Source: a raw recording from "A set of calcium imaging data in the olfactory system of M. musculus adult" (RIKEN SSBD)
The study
The authors use in vivo two-photon GCaMP imaging at several levels of the adult mouse olfactory system to compare activity during nasal airflow (natural breathing, artificial sniffing or continuous flow) and during odors at several dilutions.

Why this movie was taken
It is one trial of many, labelled amyl acetate 1:2000 (inferred from 'aa2000'); another trial in the series is an increase in nasal airflow. It was not chosen for what it shows and may be uneventful. The tissue is olfactory bulb glomeruli, probably mitral/tufted cell dendrites (inferred); GCaMP variant not recorded. Artificial sniffing, one cycle per 0.6 s (inferred). Both panels show the same 473 x 24 µm strip, 0.66 µm per pixel. Top: gray fluorescence. Bottom: dF/F against the mean of 36-41 s, 4 µm blur: black no change, red +30%, yellow +80%, white +150% or more, blue -25%, cyan -50%. 257 frames, 0.109 s apart, each the mean of 3 scans, covering 36.0-63.8 s of a 70 s recording. Stimulus times are not recorded; onset near 43 s is inferred from other trials, offset unknown. No motion or bleaching correction, and detector offset not subtracted, so movement or drift can mimic dF/F changes.

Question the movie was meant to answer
Does fluorescence in the glomeruli change during the odor trial, where, in which direction, and does it follow the sniff cycle?

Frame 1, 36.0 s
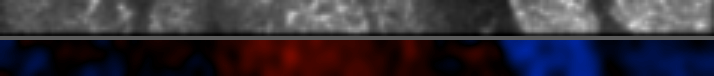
Olfactory bulb glomeruli are where the axons of sensory neurons sharing one odorant receptor converge onto the dendrites of mitral and tufted cells, with periglomerular and short-axon interneurons shaping transfer between them. The GCaMP here probably sits in mitral/tufted dendrites, so its brightness reports calcium entering as these tufts are driven by receptor input and inhibited by local circuits. In other work, each inhalation can excite glomeruli even without added odor, partly because some olfactory sensory neurons respond to airflow itself, and glomeruli differ in their timing within the sniff. Amyl acetate should recruit or suppress particular glomeruli on top of that rhythm.

This strip crosses several glomeruli, seen as patches of bright, mottled neuropil separated by darker gaps, most clearly between the two at the right end. Before the inferred odor onset they are already in different states: the central neuropil sits modestly above its own pre-odor mean, the bright glomerulus second from the right sits clearly below, its neighbour at the end slightly below, and the left ones are near zero. Because the decrease fills one glomerulus and follows its borders, glomerulus-specific calcium is more likely than a sideways shift. Probably they are at different sniff phases, but one frame cannot separate this from slow spontaneous fluctuation or focus drift.

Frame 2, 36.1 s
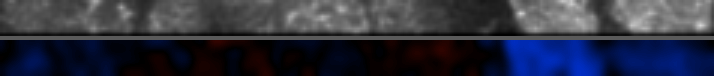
The central glomerular neuropil has lost its modest elevation within about 0.1 s, falling from clearly above its pre-odor mean to close to it. The left neuropil slips slightly below its mean, and the two right glomeruli, already low, drop a little further. If this is calcium, the central mitral/tufted tufts are probably coming off a brief airflow-driven rise, as receptor input wanes between inhalations and calcium is pumped out or buffered. The right glomeruli would then already be in their trough, which fits the idea of different sniff phases.

Two frames cannot establish a rhythm, though. Nearly the whole strip moved downward together, as a shared sniff drive would produce, but so would a small focus shift with breathing or pulse, or frame-to-frame noise. The low state of the second glomerulus from the right persists and still follows its borders, so it is not single-frame noise. A return of the central rise about 0.6 s after the last would favour sniff coupling, although movement locked to the sniff could mimic it.

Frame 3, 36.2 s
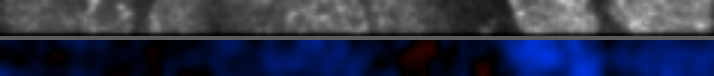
The central glomerular neuropil keeps falling and now sits slightly below its pre-odor mean, two frames after being above it. This continued decline fits mitral/tufted tufts clearing calcium between inhalations, and is less likely to be single-frame noise. The second glomerulus from the right stays the lowest and its end neighbour stays mildly low, while the far-left neuropil drifts back toward its mean, so the tufts are not all falling together.

Sideways movement is a poor rival here. A ring of neuropil around a dark centre, probably an unlabelled cell body or vessel, and a small spot in the dark gap beside the second glomerulus from the right both keep their shape, contrast and place from the first frame to this one while the central tufts lose about 17% of their baseline brightness. A small depth change, for example with breathing or pulse, is harder to exclude, because it could dim one glomerulus within its borders without displacing it.

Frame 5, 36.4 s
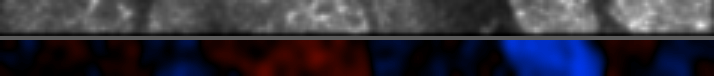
The central glomerulus rebounds, from slightly below its pre-odor mean at 36.3 s to modestly above it one frame later. The rise includes the dimmer neuropil on its left but stops sharply at its right border, where the adjoining neuropil stays near or slightly below its mean. The ring in the left neuropil and the spot in the dark gap keep their shape and place through the rise, so calcium entry into these mitral/tufted tufts looks likelier than movement. The rebound is about as fast as the preceding fall, roughly 15% in 0.2 s each way, which fits a new volley of receptor input arriving soon after the last one cleared, probably with the next inhalation. The timing is compatible with a 0.6 s sniff, but one return does not establish a rhythm.

The end glomerulus recovers in part, while its neighbour, second from the right, stays low throughout. My earlier reading of that glomerulus as being in a sniff trough now looks weaker; a slower suppressed state or a lasting focus offset fits better.

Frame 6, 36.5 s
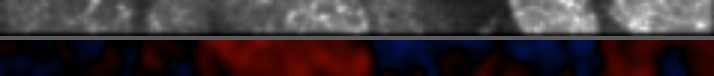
The second glomerulus from the right now joins the upswing: its mitral/tufted tufts climb from clearly below their pre-odor mean to just under it in one frame, while the central glomerulus, which rose a frame earlier, gains only slightly more. The end glomerulus moves to mildly above its mean over much of its area. This staggered order is what one inhalation would produce if receptor input reaches the glomeruli at different latencies; in other work such latencies vary from glomerulus to glomerulus, already in the glutamate signal onto the tufts (PMC8059884). Release from periglomerular inhibition could also contribute to the late, steep recovery.

So fast a recovery rules out a lasting focus offset in that glomerulus, but not a slower fluctuation: it had been low for the whole preceding 0.4 s, through the central fall and the start of the central rise, which is long for a simple sniff trough. Sniff drive on top of slower activity is the more cautious reading. The neuropil just right of the central glomerulus stays slightly low, and the spot and glomerular borders hold their place, so a field-wide brightness change or sideways shift is unlikely. A small depth change remains possible, and a full cycle has yet to repeat.

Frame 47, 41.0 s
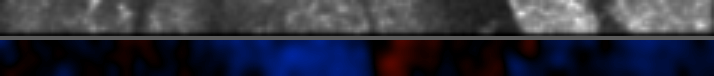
The glomeruli are still in their pre-odor state, but the interval now establishes an airflow-like rhythm. The central mitral/tufted tufts have risen and fallen eight times since 36.5 s, close to every 0.60 s, the inferred sniff period, and the latest small peak at 40.7-40.8 s has dropped clearly below the mean by 41.0 s. Each rise fits one inhalation-driven volley of receptor input followed by calcium clearance. The dimmer neuropil on the left of the central tufts cycles in step with them, while the far-left neuropil and ring share the period at another phase, peaking about one frame before the central tufts or half a second after the previous peak. Neighbours on one rhythm at different phases are not shared brightness noise.

Not every glomerulus follows the sniff. The second from the right has swung more slowly, reaching nearly 20% above its mean at about 37.2 s and settling mostly low again, with only a weak sniff component; the end glomerulus rose slowly to about +10% near 40.2 s and fell. Slow spontaneous activity explains these better than a sniff trough. The neuropil right of the centre rises a little as the central tufts fall, but it shows no consistent sniff rhythm yet. The ring and borders stay in place, so lateral drift is negligible; depth movement locked to the sniff cannot be excluded.

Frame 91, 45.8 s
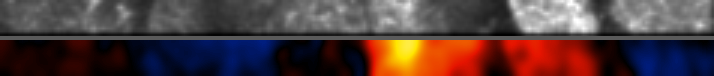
Amyl acetate has probably reached the nose, and its first sniffs drove several glomeruli at once. The neuropil just right of the central glomerulus begins to rise at about 43.5 s, the central tufts a frame later, and the second glomerulus from the right only at 43.7-43.8 s. By 43.9 s all three are strongly raised, averaging about +100%, +90% and +55%, while the dim neuropil left of centre is not recruited. Edges that follow glomerular borders, and a dark gap that gains little, point to calcium entry driven by odor-specific receptor input rather than movement or focus drift.

The glomeruli then part ways. The central tufts, as strongly driven as their neighbour at first, fall below +30% by 44.6 s and by 45.8 s return almost to their mean between sniffs: a large but transient response. Receptor adaptation or rapidly recruited inhibition could end it. The glomerulus just right of centre stays well above its mean, with local peaks near +140% on the first sniffs and again at 45.6 s, so each inhalation adds calcium before the last has cleared. The second glomerulus from the right declines to +20 to +35%. The far-left neuropil is starting to swing more widely with the sniff, later than the rest. The end glomerulus and the dim neuropil left of centre stay low, but both were often low before odor, so suppression is unproven.

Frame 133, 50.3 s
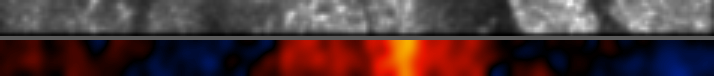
Amyl acetate's response has narrowed and weakened but not ended. The strongest responder, just right of the central glomerulus, now cycles between about +50% and +85% at its brightest part, down from a peak near +140%. It and its dimmer neighbour still never return to their means within the sniff, and the two rise and fall together. Receptor adaptation, growing local inhibition or fading odor could each explain the decline; in other mice, habituation of glomerular responses to prolonged odor arose mainly in the sensory neurons (PMC4585128).

The second glomerulus from the right lost its response by about 46.6 s, and now stays below its mean for most of the sniff, only nearing it at 50.3 s. Post-excitatory inhibition is possible, but this glomerulus was often equally low before odor. Its borders hold, making lateral drift unlikely.

The far-left neuropil has gone the other way: its mean has climbed to about +10%, and its swings have more than doubled, to peaks of about +15% each sniff. It still peaks about one frame before the central tufts. A slowly building odor response or altered airflow drive could explain this.

The central tufts fall to about their mean by 50.0 s and climb again from 50.2 s, and the second glomerulus from the right follows one frame later, as at 36.4-36.5 s. That repeated order strengthens the case for sniff-locked drive with different latencies, although sniff-locked movement remains possible.

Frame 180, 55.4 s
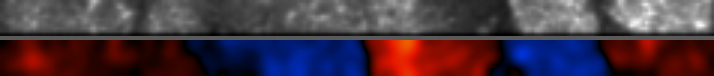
The amyl acetate response persists in the strongest glomerulus, just right of the central one, but its sniffs are uneven. Its mean over the interval is about the same as in the preceding seconds, so receptor drive and adaptation or inhibition have probably reached near-balance; yet it surges at 50.9 s, dips to its lowest since odor onset at about 53.7 s, then surges again at 54.5-54.7 s, locally above +110%. The dimmer neuropil beside it follows every change. Meanwhile the central tufts and the far-left neuropil keep their usual 0.6 s cycles through the dip and both surges, so a missed sniff is unlikely; varying odor supply or input to that glomerulus alone fits better.

The central tufts rise briefly each sniff, then by 55.4 s fall clearly below their mean, deeper than earlier in the odor response and like the lower troughs before odor. The second glomerulus from the right stays at or below its mean.

The end glomerulus jumps from about 10% below its mean to 17% above it within 0.25 s at 54.6-54.8 s, and is still raised. Its inner and outer parts rise together, and its fluctuations do not follow the sniff, so a spontaneous burst or late network effect is likelier than slow focus drift. Odor suppression there now looks less likely.

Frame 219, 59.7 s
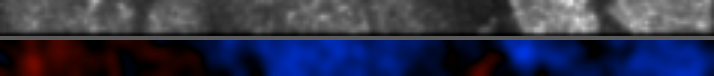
Amyl acetate drive has probably ended. The strongest responder, just right of the central glomerulus, fell from its last sniff peak at 55.1 s to its pre-odor mean by about 56.0 s and now sits slightly below it, with no sniff modulation left; its dimmer neighbour followed. After a plateau, such a complete loss fits odor removal and calcium clearance better than gradual adaptation, though the offset time is unknown.

The glomeruli that responded only early are now depressed. The central tufts dropped to troughs near -25% between 56 and 57 s, and the second glomerulus from the right held about -15 to -25% until 58.5 s before a brief return to its mean near 59 s. The central tufts kept cycling with the sniff, at roughly half their earlier amplitude and entirely below their mean, and have regained part of the loss by 59.7 s. A recovering depression argues against bleaching. Inhibition could cause it, but in other work suppressed mitral/tufted calcium nearly always came with reduced glutamate input (PMC8059884), so weaker receptor drive is at least as likely.

The neuropil between the far-left region and the dim area left of centre rose to about +15% near 57 s as the far-left swings declined. The end glomerulus burst again at 56.6 s, after the main responder had already fallen silent, then dropped below its mean, so an odor-linked response there looks weaker than spontaneous bursts. Glomerular borders hold, so large lateral drift is unlikely.

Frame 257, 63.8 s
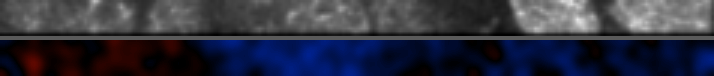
The central glomerulus has kept its sniff rhythm while slowly regaining its level, without the amyl acetate response. Its mitral/tufted tufts rise with every sniff of the interval, and the peaks climb back to about the pre-odor mean from 60.5 s onward while the troughs stay below it. The last cycle runs from clearly below the mean at 63.3 s to just above it at 63.5-63.6 s and below again by 63.8 s, as one inhalation's receptor volley followed by calcium clearance would produce. A partial recovery under continued scanning means the depression after odor was temporary, which favours inhibition or reduced receptor drive over bleaching.

The second glomerulus from the right stays near -15% for most of the interval and approaches its mean only in the last half second, rising about one frame after the central tufts in the final sniff, as in the earlier order. The far-left neuropil falls as the central tufts peak, while its neighbour across the dark gap stays raised. These differing phases, with borders in place, support glomerulus-specific sniff latencies, although sniff-locked depth movement remains possible.

The former strongest responder stays slightly below or near its mean with no clear sniff modulation, supporting odor removal. The left neuropil across the dark gap remains mildly elevated, which could be slow activity or focus drift.

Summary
Each glomerulus pools input from sensory neurons sharing one odorant receptor, and probably mitral/tufted dendrites report it here as calcium. Before odor, the central tufts rise and fall every 0.60 s, as inhalation-driven input would produce; the far-left neuropil keeps the same period at another phase, while the two right glomeruli fluctuate mostly more slowly. At 43.5-43.8 s amyl acetate probably arrives: the glomerulus just right of centre, the central glomerulus and the second from the right switch on in that order within about three frames, to mean rises of about 100%, 90% and 55%. The central response fades to its mean between sniffs by about 45.8 s and the second from the right loses its response by about 46.6 s. The one right of centre settles to a sniff-modulated plateau (mean near +40%), probably through receptor adaptation or local inhibition, and collapses between 55.2 and 56.0 s, so odor was probably removed about then. Afterwards the two transient responders sink to about -25%. The central one keeps cycling with the sniff and partly recovers by 63.8 s. Sideways movement stays below about half a micrometre; sniff-locked depth movement could contribute to small fluctuations, but hardly to the large, bordered responses.

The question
Largely answered for this trial. Fluorescence rises in three glomeruli at odor onset. The one just right of centre, with its dimmer neighbour, stays raised for about 12 s; the central one and the second from the right respond only early. The far-left neuropil builds up slowly to about +10%, with larger sniff swings. The dim neuropil left of centre is not excited. Fluorescence falls clearly only after the odor response, in the central glomerulus and the second from the right; suppression during odor is unproven, because low glomeruli were often low before. The sniff period appears in the central and left neuropil before, during and after odor, and in the main responder only during odor (0.60 s). The end glomerulus shows irregular bursts that follow neither sniff nor odor. Without airflow and valve records, coupling rests on the matching period. In the companion trial with increased airflow, from the same field, the central glomerulus, the dim neuropil on its left and the second from the right rise by about 45-55%, but the main responder by only about 27% and briefly. That makes an airflow step a poor explanation of the odor pattern.

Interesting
1. Airflow and odor sensitivities combine differently in each glomerulus. The dim neuropil left of centre follows airflow but ignores amyl acetate, the one right of centre does nearly the reverse, and the central glomerulus responds to both. Receptors may differ in airflow sensitivity. Moderately sure, from one trial of each; test with sniff-triggered averages across airflow rates and odor dilutions, using a calcium-insensitive reference to exclude movement.

2. The main responder dips at about 53.7 s and surges at 54.4-54.7 s, shortly before its response ends, while the central and far-left sniff cycles continue normally. A missed sniff is therefore unlikely; fluctuating odor delivery, or a change in that glomerulus's own input or inhibition, fits better. Low confidence from one trial; record odor concentration at the nose and look for the same surge across repeats.

3. After odor, the central glomerulus and the second from the right fall to about -25%, and the centre's sniff swings roughly halve before recovering. Both also drop below baseline, less deeply in the centre, late in the airflow trial, from about 56 s, so the depression is probably not specific to odor, and its recovery in the centre argues against bleaching. Reduced receptor drive, periglomerular or short-axon inhibition, or changed airflow could explain it; other work found mitral/tufted suppression nearly always mirrored in glutamate input (PMC8059884). Moderately sure of the event, unsure of the cause; image receptor terminals alongside the tufts and locally block GABA receptors.

